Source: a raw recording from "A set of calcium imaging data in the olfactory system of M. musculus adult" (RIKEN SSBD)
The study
In vivo two-photon GCaMP imaging of sensory neuron cell bodies, their axon terminals in glomeruli, and mitral/tufted cells, comparing activity during nasal airflow (natural breathing, artificial sniffing or continuous flow) and during odors at several dilutions.

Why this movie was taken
It is one odor trial of many, here carvone 1:1000 (dilution inferred from the file name), in a living tracheotomized mouse. GCaMP3 reports calcium in mitral/tufted cells (dendrites in glomeruli, inferred). Artificial sniffing, one cycle per 0.6 s (inferred). Both panels show the same 509 x 509 µm field. Left: fluorescence in gray. Right: dF/F against the mean of 48-53 s; black no change, red +30%, yellow +80%, white +150% or more, blue -25%, cyan -50%. 88 frames, 0.429 s apart, cover 39.9-77.3 s of an 81 s recording. Odor times are not recorded; onset at about 55 s is inferred from other sampled trials of the series. Limits: 3-frame running mean, spatial blur, no motion or bleaching correction, detector offset not subtracted; single sniffs are not resolved, and fast flicker or banding may be aliasing.

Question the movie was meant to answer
Does calcium signal in this field change around the inferred odor time, and if so where, in which direction and for how long?

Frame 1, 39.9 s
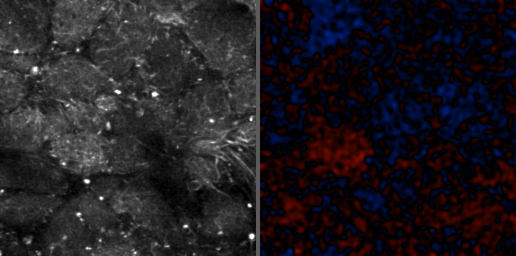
The mitral and tufted cells here are output neurons of the olfactory bulb. Each typically sends one apical dendrite into a single glomerulus, where its tuft receives glutamate from sensory axons that all carry the same odorant receptor. Tuft calcium rises through synaptic input, dendritic excitation and back-propagating spikes, while periglomerular and other interneurons restrain it. GCaMP3 fills rounded territories that look like glomeruli, separated by dim seams that are probably the cell-poor or unlabelled tissue between them. The fibres fanning out at one side are probably labelled dendrites crossing the plane.

Carvone should drive only glomeruli whose receptors bind it, directly or through the network, and inhibition could lower calcium in others. Airflow itself can also excite sensory neurons mechanically, so the artificial sniffs already supply rhythmic input before any odor; in awake mice, plugging a nostril lowers resting glomerular activity (PMC13116878).

The field is now in this pre-odor state, about 15 s before the inferred onset. Calcium is near its later reference level but uneven: one fluorescent glomerulus left of centre sits about 8% above it, and territories above and to its right sit slightly below. Because these differences fill glomerulus-sized patches, they probably reflect glomerulus-specific ongoing or airflow-driven activity, though slight tissue movement or bleaching could contribute. A single moment cannot show how fast they change.

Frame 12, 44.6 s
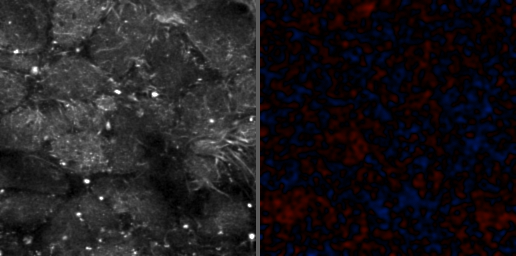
The mitral and tufted cell tufts are fluctuating around their resting calcium level, with no sustained response, as expected about 10 s before the inferred odor onset. The glomerulus left of centre loses nearly all of its elevation by 40.3 s, rises again by about 5% at 44.2 s and is already fading at 44.6 s. A territory below centre dips at 40.8 s and one right of centre at 41.6 s, each by roughly 7-8%, and both then weaken. These excursions come and go within about a second, near the limit set by the running mean.

Patches that rise and fall separately argue against bleaching or whole-field motion as the main cause. Tufts within one glomerulus share sensory input and local inhibition, so they probably fluctuate together with spontaneous or airflow-driven drive. Aliasing of the 0.6 s sniff rhythm could also create some of this flicker. A carvone response should therefore outlast and exceed these excursions, which stay near or below 10%.

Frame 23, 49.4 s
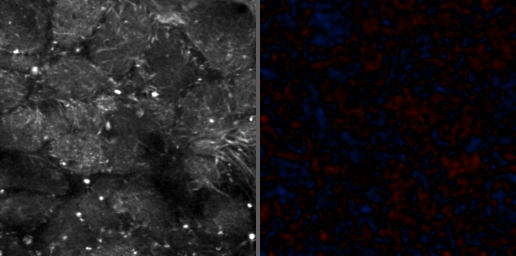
The mitral and tufted cell tufts are still fluctuating without a lasting response, but part of the fluctuation is now shared across glomeruli. Calcium signal falls slightly over much of the field at 46.3-46.8 s, most clearly in a territory left of centre, and most of it recovers by 48.5 s, when several patches sit weakly above reference. The glomerulus just above that territory does the opposite, rising at 46.8-47.6 s and losing the excess by 48.5 s.

A widespread dip fits a common change in airflow-driven input or network inhibition, though slight axial movement could also dim many glomeruli together; this qualifies my earlier view that the fluctuations are mainly separate. The opposing neighbours still suggest glomerulus-specific drive, probably because their tufts receive different receptor input and local inhibition. Near-zero change at 49.4 s is partly built in, since this moment lies within the reference period, and does not show that activity has become quieter.

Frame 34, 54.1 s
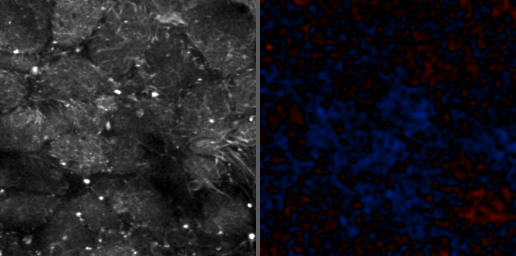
The mitral and tufted cell tufts keep fluctuating, but just before the inferred onset the activity splits into a broad dip and one local rise. Until 53.2 s the excursions are brief: the strongly fluorescent glomerulus left of centre rises at 50.2 s and is back near reference by 51.1 s, when a territory right of centre dips, and a patch below centre is raised at 51.9-52.4 s. At 54.1 s calcium signal is lower across several central territories and some of the fibres, while the glomerulus at the lower right rises modestly.

Because the dip crosses glomerular boundaries, it probably reflects weaker shared airflow drive, wider network inhibition or slight tissue movement. The opposite rise is harder to explain by a uniform loss of signal and may be receptor-specific input. Both match earlier flicker in size, and odor timing is uncertain, so this could be ongoing activity or the first effect of carvone; persistence would separate them.

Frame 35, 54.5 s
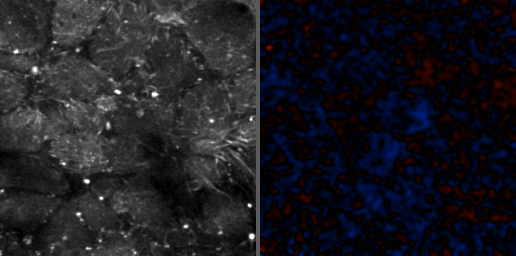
The mitral and tufted cell tufts have not yet settled into an odor response: the local rise seen at 54.1 s is already fading and the broad dip is partly recovering. Calcium signal in the glomerulus at the lower right falls back to scattered, weak excess, so its rise looks like another brief excursion, not the start of lasting carvone drive. Because neighbouring time points share raw frames in the running mean, a loss this fast counts against a sustained input there.

The dip now lingers mainly in central territories, most clearly in one with a fairly sharp edge on the side toward the fibres. That edge hints at a glomerular boundary, so those tufts may be receiving less airflow-driven excitation or more local inhibition, although slight tissue movement remains possible. A faint rise above the fibre fan is no larger than earlier flicker. Carvone may simply not have reached the epithelium yet.

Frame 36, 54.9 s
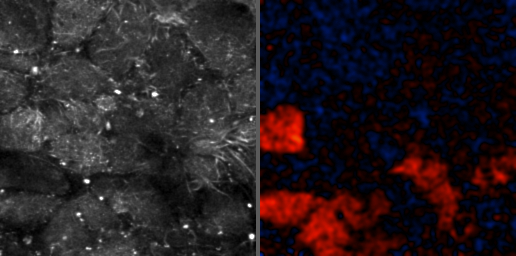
Several sets of mitral and tufted cell tufts switch on together, almost certainly the start of the carvone response, since the timing matches the inferred onset and the rise far exceeds earlier flicker. Calcium signal climbs by roughly 20% within one 0.43 s step in a sharply bounded glomerulus at the left edge, in a cluster of glomeruli at lower left and in a dim zone between the centre and the fibre fan, and by about 10% among the fibres. The running mean probably dilutes the true jump.

Sensory axons whose receptors bind carvone are probably releasing glutamate onto these tufts, with dendritic excitation and spikes adding calcium. The strongly fluorescent glomerulus left of centre, an earlier fluctuator, stays near reference beside its active neighbour, which argues for receptor-specific input over a general airflow surge or movement. The dim zone is less certain: dendrites or out-of-focus glomeruli could contribute. All the active tissue lies below one scan line that cuts across the top of the left-edge glomerulus, so the beam had probably passed the upper field before the input arrived. Silence there is not yet evidence of no response.

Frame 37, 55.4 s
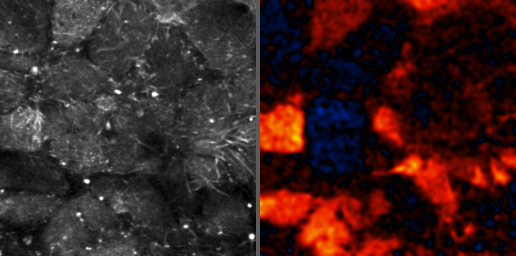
The carvone response is growing and now shows in more glomeruli, while some neighbours start to fall. In the first responders, calcium signal climbs to roughly 35-45%, and the left-edge glomerulus is now visibly brighter in raw fluorescence; part of this growth is the running mean catching up. A glomerulus at the top edge rises about 20% and a large one at upper left about 14%. Both lie in the upper field, which the beam had probably crossed before the input arrived, so their lateness need not mean weaker receptor binding. The compact territory near the centre is different: it shares scan lines with the left-edge glomerulus but was flat at 54.9 s and is now up about 28%, so its tufts probably start a fraction of a second later.

Two adjoining territories left of centre, including the earlier fluctuator, drop by about 5% with sharp borders beside their active neighbour. That pattern fits reduced airflow drive or lateral inhibition through periglomerular or short-axon cells better than movement, but the dip must persist to exceed earlier flicker. Separate hot spots among the fibres and a tapering process in the dim zone strengthen the case for dendritic signal there.

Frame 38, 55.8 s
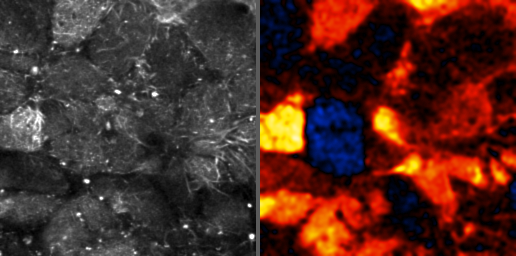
The carvone response keeps growing in nearly all active glomeruli, but at different rates. Mitral and tufted cell tufts in the left-edge glomerulus climb from about 45 to 88% and those in the compact central territory from about 28 to 67%, while the glomeruli at the top edge and upper left more than double. The larger lower-left glomerulus, which started with the left-edge one, gains much less, from about 39 to 50%. The running mean could stretch a single step into this rise, but it would not by itself make glomeruli that started together grow so differently, so they probably differ in receptor drive, adaptation or local inhibition.

Weaker recruitment of about 15-20% appears in the glomerulus above the fibres and in a dim zone below the left-edge glomerulus.

The two dipping territories now form one sharply bounded block, slightly deeper at about -9%, while the area above them returns toward reference. This selective persistence strengthens the case for local inhibition or loss of airflow drive, although successive time points share raw frames.

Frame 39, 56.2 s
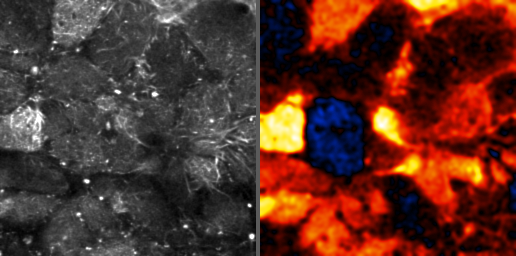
The carvone response has split into glomeruli that are still gaining calcium and others already past their peak. Mitral and tufted cell tufts in the left-edge glomerulus and the compact central territory reach roughly 100-110%, though the left-edge gain is slowing. The late-joining zone below the left-edge glomerulus strengthens to about 25-30%. Meanwhile the larger lower-left glomerulus and the most lateral hot spots among the fibres lose signal, while the smaller lower-left glomerulus is still rising.

Opposite trends at the same moment argue against a common change in airflow or movement. The fading territories are probably losing drive through receptor adaptation, depression at the axon terminals or growing local inhibition, while sustained receptor input lets calcium accumulate elsewhere, including in other early starters.

The suppressed block keeps its outline and depth, with a thin seam of near-zero change across it, which supports two adjoining glomeruli. It has now outlasted most of the overlap of the running mean, so a real loss of drive or lateral inhibition is more likely than flicker.

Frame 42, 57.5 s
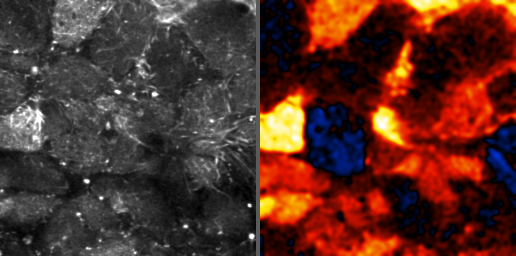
The carvone response is sorting into sustained, fading and reversing components. Mitral and tufted cell tufts in the left-edge glomerulus and the compact central territory hold at roughly 100-115%, so their sensory drive probably still balances calcium removal. The narrow zone above the central one strengthens slightly. In the dim zone, calcium signal falls steadily from about 70% to 40%, and the larger lower-left glomerulus keeps fading.

The lateral fibres reverse: their hot spots vanish by 57.1 s and an elongated dip, about 13% at its deepest, widens along them. Simple decay should stop at baseline, so these dendrites have probably lost ongoing airflow-driven activity, perhaps through weaker sensory input or delayed periglomerular or granule cell inhibition. Thin fibres are also sensitive to slight axial movement, although the steady neighbouring glomeruli argue against a large shift.

The suppressed block begins to recover in its upper part while the lower part stays down, strengthening the case for two glomeruli under separate control.

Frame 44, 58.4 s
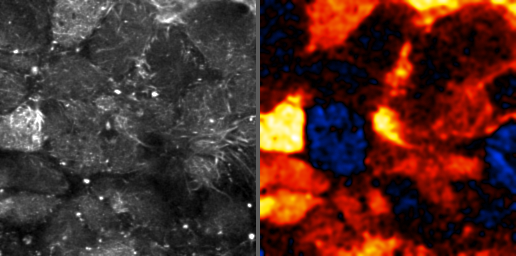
The carvone response is now waning in most glomeruli, with the left-edge one the clearest exception, and suppression deepens. Mitral and tufted cell tufts there stay near 110%, but the compact central territory slips from about 104 to 84%. Over the same 0.9 s, the glomerulus above the fibres falls from about 29 to 19%, the dim zone from about 41 to 27%, and the upper-left glomerulus loses about a quarter of its excess. Because the left-edge response persists, the odor is probably still present. The others are more likely losing input through adaptation, terminal depression or local inhibition, and starting strength alone does not decide which ones: the central territory was almost as strong as the left-edge glomerulus.

The dip along the lateral fibres widens and deepens to about -10%, and to -15% locally, while a thin strip beside it stays raised, which argues against simple dimming of the whole region. The suppressed block fills in again almost uniformly, so its upper-part recovery at 57.5 s was brief and gives little support for separate control. Having lasted about 3 s, the block's suppression now clearly outlives earlier flicker, favouring lost sensory or airflow drive or sustained inhibition.

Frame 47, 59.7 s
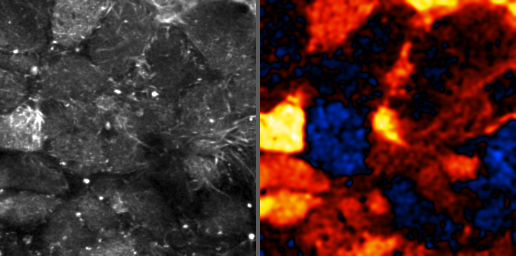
Carvone drive is narrowing onto fewer glomeruli. Mitral and tufted cell tufts in the left-edge glomerulus stay close to their earlier level, while the compact central territory slips further to about 75%. Calcium signal in the dim zone falls to roughly 10%, mostly by 59.2 s, and the glomerulus above the fibres also keeps fading. The glomerulus just below the fibre fan, which had merged with the dim zone, holds at about 30% and now stands alone, so its tufts probably receive their own, longer-lasting receptor input. Much of the dim-zone signal may instead be dendritic or out of focus.

Below centre, scattered weak dips join by 58.8 s into a continuous territory that extends further by 59.2 s and persists. At only about 5%, this dip is no deeper than the same tissue's pre-odor fluctuation, so only its persistence suggests a small loss of airflow drive or slowly built inhibition. Active tufts directly beside it argue against general dimming.

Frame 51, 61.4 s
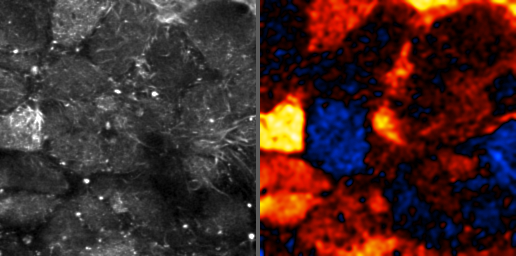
The carvone response keeps narrowing, and one of its two strongest glomeruli clearly gives way. Mitral and tufted cell tufts in the left-edge glomerulus ease only to about 95%, while the compact central territory slides gradually from about 75 to 52%. Strong activation alone therefore does not guarantee a lasting response. The central tufts are probably losing receptor drive through adaptation or terminal depression, or meeting more local inhibition, while input to the left-edge glomerulus holds. With another odor, loss of responsiveness after long exposure was traced mainly to the sensory neurons (PMC4585128).

The glomerulus below the fibre fan eases from about 31% to 23% by 61.0 s, then drops to about 15%, so its input outlasted that of the dim zone but is now fading too.

Suppression separates in the same way. The block left of centre, now near -10%, and the lateral fibres stay down for about 6 and 4 s, which fits continuing inhibition or lost airflow drive. The weak dip below centre becomes patchier, so whatever lowered it was probably more transient.

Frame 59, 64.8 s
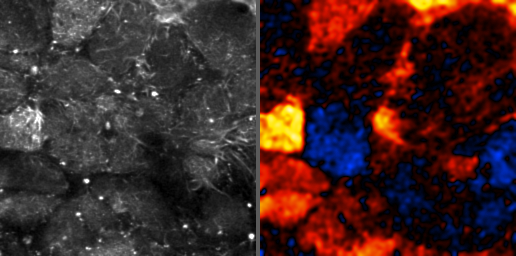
The carvone response is in a slow-decline phase: no new glomeruli join, and most active mitral and tufted cell tufts lose calcium gradually. The left-edge glomerulus remains strongest but eases to roughly 75%, while the compact central territory, after a small rebound near 62 s, is back near 50% and the narrow zone above it weakens. The glomerulus above the fibres fades to patchy, weak excess. Such gradual loss fits adaptation or terminal depression under continuing odor better than abrupt odor removal.

The glomerulus below the fibre fan behaves differently, recovering from about 15% to 25% by 62.7 s, then easing again. Its drop at 61.4 s was therefore partly a transient dip, not the end of its response. Its input probably fluctuates, though aliasing of the sniff rhythm could contribute.

Suppression lasts too: the block left of centre has stayed down about 9 s and the lateral fibres about 7 s. The block's upper edge now weakens to about -5% while its lower part holds near -13%, a change too small to call recovery.

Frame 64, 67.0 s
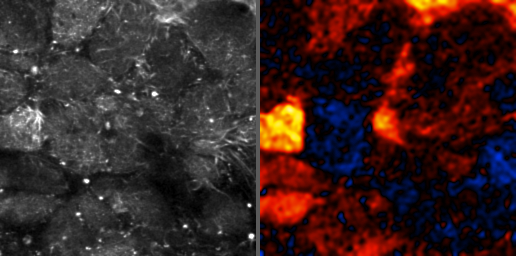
The carvone response is now relaxing from both sides: excited mitral and tufted cell tufts keep losing calcium while the suppressed block left of centre begins to recover. That block stays near -10% through about 66.1 s, then weakens over the next 0.9 s to patchy dips of about 5%, with its formerly deeper lower part losing most of its extra depth. It has stayed down about 11 s, and its brief recovery at 57.5 s reversed, so this one must still prove lasting.

Meanwhile the upper-left glomerulus fades unevenly from about 25% to 14%, and the glomerulus below the fibre fan falls to about 8%, mostly after 65.7 s. The left-edge glomerulus eases to about 65% and the compact central territory to about 45%. Opposite shifts toward reference argue against bleaching. Declining excitation may recruit less lateral inhibition, or airflow drive is returning; odor may be ending, but the persistent strong responders give no clear offset. The lateral fibres stay suppressed, so the loss of activity is not lifting everywhere at once.

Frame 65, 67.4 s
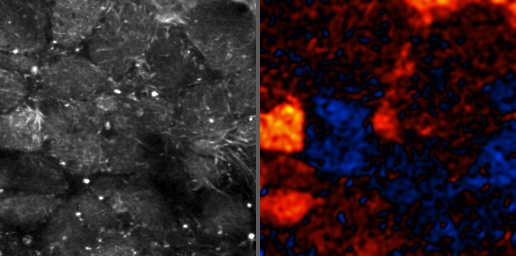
The carvone response now drops in the mitral and tufted cell tufts that had lasted longest, and odor drive may be ending. In one 0.43 s step, calcium signal in the left-edge glomerulus falls from about 64% to 45%, and the compact central territory halves from about 44% to 23%. The top-edge glomerulus and the narrow zone above the central one also fade, and the last excess at upper left nearly disappears.

Earlier declines came at different times in different glomeruli, as adaptation or local inhibition could produce. A shared fall this fast, about 12.5 s after the response began, fits loss of receptor input with calcium then clearing from the tufts. A dip in airflow drive is still possible until the fall proves lasting. Dimming by movement is less likely, since inactive territories change much less.

The block left of centre fills in again by only 2-3 percentage points. That is within earlier flicker, so it neither cancels the recovery that began at 67.0 s nor shows that suppression is ending.

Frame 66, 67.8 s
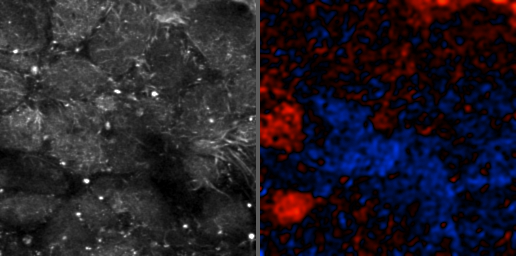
The carvone response is collapsing in its longest-lasting mitral and tufted cell tufts, strengthening the case that odor drive has ended. In another 0.43 s step, calcium signal in the left-edge glomerulus falls from about 45% to 13%, and the compact central territory from about 23% to 5%. The running mean probably blurs an even sharper fall. The smaller lower-left glomerulus loses much less, from about 29% to 20%, so its tufts may clear calcium more slowly or keep some input.

Suppression spreads as excitation drops. The territory beside the lower part of the suppressed block, weakly excited by about 5-15% for most of the response, falls from near reference to about -12%, and a continuous dip now reaches through the formerly excited dim zone toward the fibres. The weakly active zone below the left-edge glomerulus also slips just under reference. Passive calcium clearance should stop near reference, so lingering inhibition or reduced airflow drive probably adds to it. Slight axial movement could contribute to this broad dip, but not readily to the much larger losses in active glomeruli.

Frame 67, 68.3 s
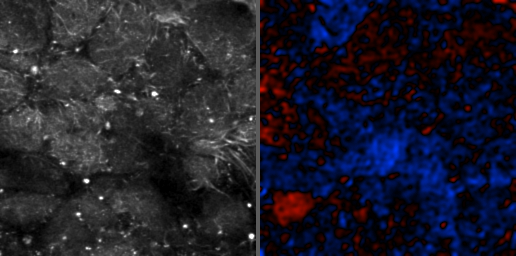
The mitral and tufted cell tufts have now lost nearly all their carvone-driven calcium, so odor drive has very probably ended. Calcium signal in the left-edge glomerulus drops from about 13% to patchy excess near 3%, the compact central territory slips to about -5%, and the top-edge glomerulus falls from roughly 13% to just below reference. Most of the left-edge response has gone within about 1.3 s, fitting abrupt loss of receptor input followed by calcium extrusion and GCaMP3 unbinding. The smaller lower-left glomerulus still holds about 12%, which favours residual sensory input or slower clearance there. Its larger neighbour, which had faded early, is already at reference.

Suppression is shifting between glomeruli. The block left of centre weakens to about -5%, while the territory beside its lower part reaches about -14%. The upper-left glomerulus, which carvone had excited, swings below reference by about 8%, and the zone below the left-edge glomerulus falls further. Post-odor inhibition, lingering adaptation or altered airflow drive could explain these undershoots, but the newest is still flicker-sized.

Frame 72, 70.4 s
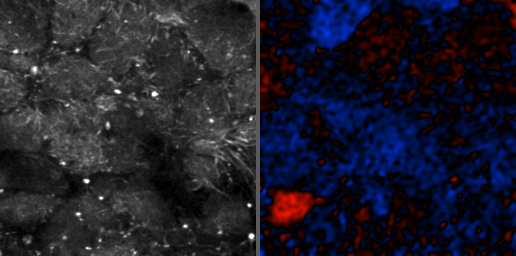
After odor drive has very probably ended, the mitral and tufted cell tufts settle into different aftereffects instead of returning together to rest. Calcium signal in the smaller lower-left glomerulus turns up from about 12% to 18% at 68.7 s and holds near 15-20%. Slow clearance can only lower calcium, so its tufts are probably receiving continuing or renewed excitation; the step is small, but a similar upturn follows the collapse in two sister recordings of this field. Receptors sensitive to residual carvone or rebound after inhibition could explain it.

Most other strong responders undershoot. The left-edge glomerulus loses its last excess and settles near -7%, the central territory near -8%, and the top-edge glomerulus dips to about -10% and begins to recover. The upper-left dip deepens to about -12% and has lasted over 2 s, so it now looks like real suppression. In awake mice, mitral and tufted activity after an odor also tends to oppose the activity during it (PMC13066794). Meanwhile the deep central dip weakens to about -9%. These opposite shifts fit local changes in inhibition or airflow drive better than bleaching.

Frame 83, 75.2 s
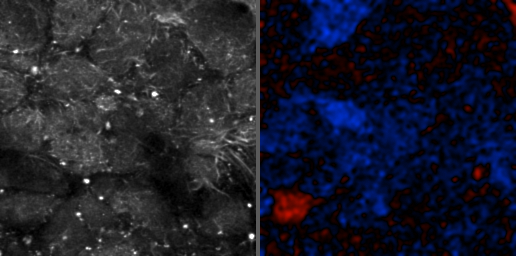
The mitral and tufted cell tufts have entered a slow aftermath: no further carvone response appears, but a few glomeruli remain away from rest about 7 s after odor drive probably ended. Calcium signal in the smaller lower-left glomerulus wavers and eases from about 20% to 12%. Such a persistent excess, many times longer than the collapse of the left-edge response, supports continuing excitation there, probably from residual carvone or altered receptor-specific drive.

Suppression becomes more local. The upper-left dip holds near -12%, now for about 7 s, so inhibition, adaptation or reduced airflow drive there outlasts the odor. The broad central dip turns patchy, while from 72.1 s the upper part of the block that carvone had suppressed falls again to about -11% and mostly stays down. The block's lower part, the strongly fluorescent glomerulus, sits near -4%, so two glomeruli that dipped together under odor now recover separately. Uniform bleaching would not produce this regrouping, though it could add a slight general loss. A small rise beside a dip among the fibres could be dendritic activity, but slight movement could create that pairing.

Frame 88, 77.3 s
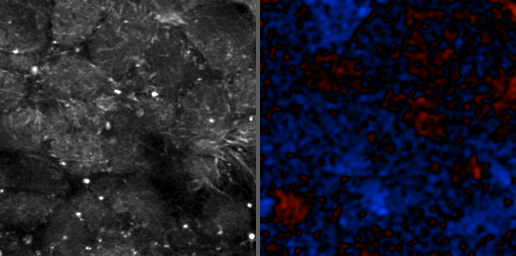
The mitral and tufted cell tufts remain in the slow aftermath, with residual suppression shifting between glomeruli and no renewed carvone response. The upper part of the formerly suppressed block returns gradually from about -12% to -8% by 76.9 s and -4% at 77.3 s, while a territory below centre that carvone had excited to about 35-40% deepens to about -16%. These opposite changes favour local shifts in inhibition or airflow drive over bleaching. The upper-left dip has lasted about 9 s but turns patchier and weaker at 77.3 s.

Calcium signal in the smaller lower-left glomerulus holds near 10% until 76.9 s, then slips to about 6%. Its excitation may finally be easing, but one step is no larger than its earlier wavering. Weak rises right of centre and at the right edge at 77.3 s are also flicker-sized.

Overall, this field shows selective excitation lasting up to about 13 s from the inferred onset, alongside suppression in other glomeruli, with some changes in both directions outlasting the probable odor end. The response map and much of this aftermath recur in two sister carvone recordings of the same field, whereas the pre-odor fluctuations do not, so both are probably tied to the odor delivery and not to drift.

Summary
Mitral and tufted cells receive glutamate in glomeruli from sensory axons sharing one odorant receptor, while local interneurons restrain them. GCaMP3 probably reports calcium mainly in their apical tufts. From 39.9 to 54.5 s, individual glomeruli fluctuated by up to about 10%, plausibly from spontaneous or airflow-driven input.

At 54.9 s several glomeruli switched on together, and others joined by 55.8 s; part of this staggering is scan order. The left-edge glomerulus and compact central territory reached about 100-120% by 58 s. From 55.4 s, a block of probably two glomeruli beside the left-edge one fell to about -10%; the lateral fibres followed at about 57 s. Most other glomeruli, including the central one from 58 s, faded over the next seconds, probably through adaptation, terminal depression or inhibition. The left-edge glomerulus declined slowly, then collapsed between 67.0 and 68.3 s, which fits odor removal. Afterwards the smaller lower-left glomerulus stayed raised near 20%, easing to about 6% by 77.3 s, while several former responders undershot by about 7-14%.

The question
Yes: calcium signal changes around the inferred odor time, in both directions and by location. The 54.9 s frame shows selective onset, 58.4 s shows strong excitation beside the suppressed block, and 67.4 s shows the late fall. The strongest excitation lasts about 13 s; suppression of the block lasts about as long, with partial recoveries. At 77.3 s only weak deviations remain.

The movie answers where, direction and approximate duration clearly. Two sister carvone recordings of the same field show nearly the same response map, with onset within about half a second, so the pattern is tied to the trial structure. It only partly ties it to carvone itself, because odor timing is unrecorded and no blank was compared. It cannot separate odor from airflow effects, resolve sniffs or identify the source of suppression, and percentages are probably underestimates because detector offset was not subtracted.

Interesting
1. The suppressed block directly adjoins the strongest responder and dips in all three recordings. Lateral inhibition is one explanation, but imaging of glutamate and calcium in the same glomeruli found that suppressed mitral/tufted calcium nearly always came with reduced glutamate (PMC8059884), so lost sensory or airflow-driven input is at least as likely. I am confident of the dip, but unsure of its cause. Imaging sensory terminals in the same glomeruli, pausing airflow and locally blocking GABA receptors would help separate these.

2. The smaller lower-left glomerulus kept a weak excess after the others collapsed, with a small upturn at 68.7 s; similar upturns follow the collapse in the sister recordings. Its larger neighbour, which started with it, faded early and kept nothing. Sensitive receptors detecting residual carvone, or rebound, could explain it. I am confident of the persistence, not of its cause. Measured odor concentration, a dilution series and terminal imaging would test this.

3. The upper-left glomerulus was excited at 58.4 s but sits about 12% below reference from 68.7 s. The same reversal occurs in both sister recordings, so an odor-linked undershoot is more likely than drift, although the territory also dipped by about 5% at 39.9 s. In awake mice, mitral and tufted activity after odor tends to oppose activity during it (PMC13066794). Post-excitatory inhibition, adaptation or reduced drive could produce it. Blank trials and longer recordings after odor would show its cause and duration.

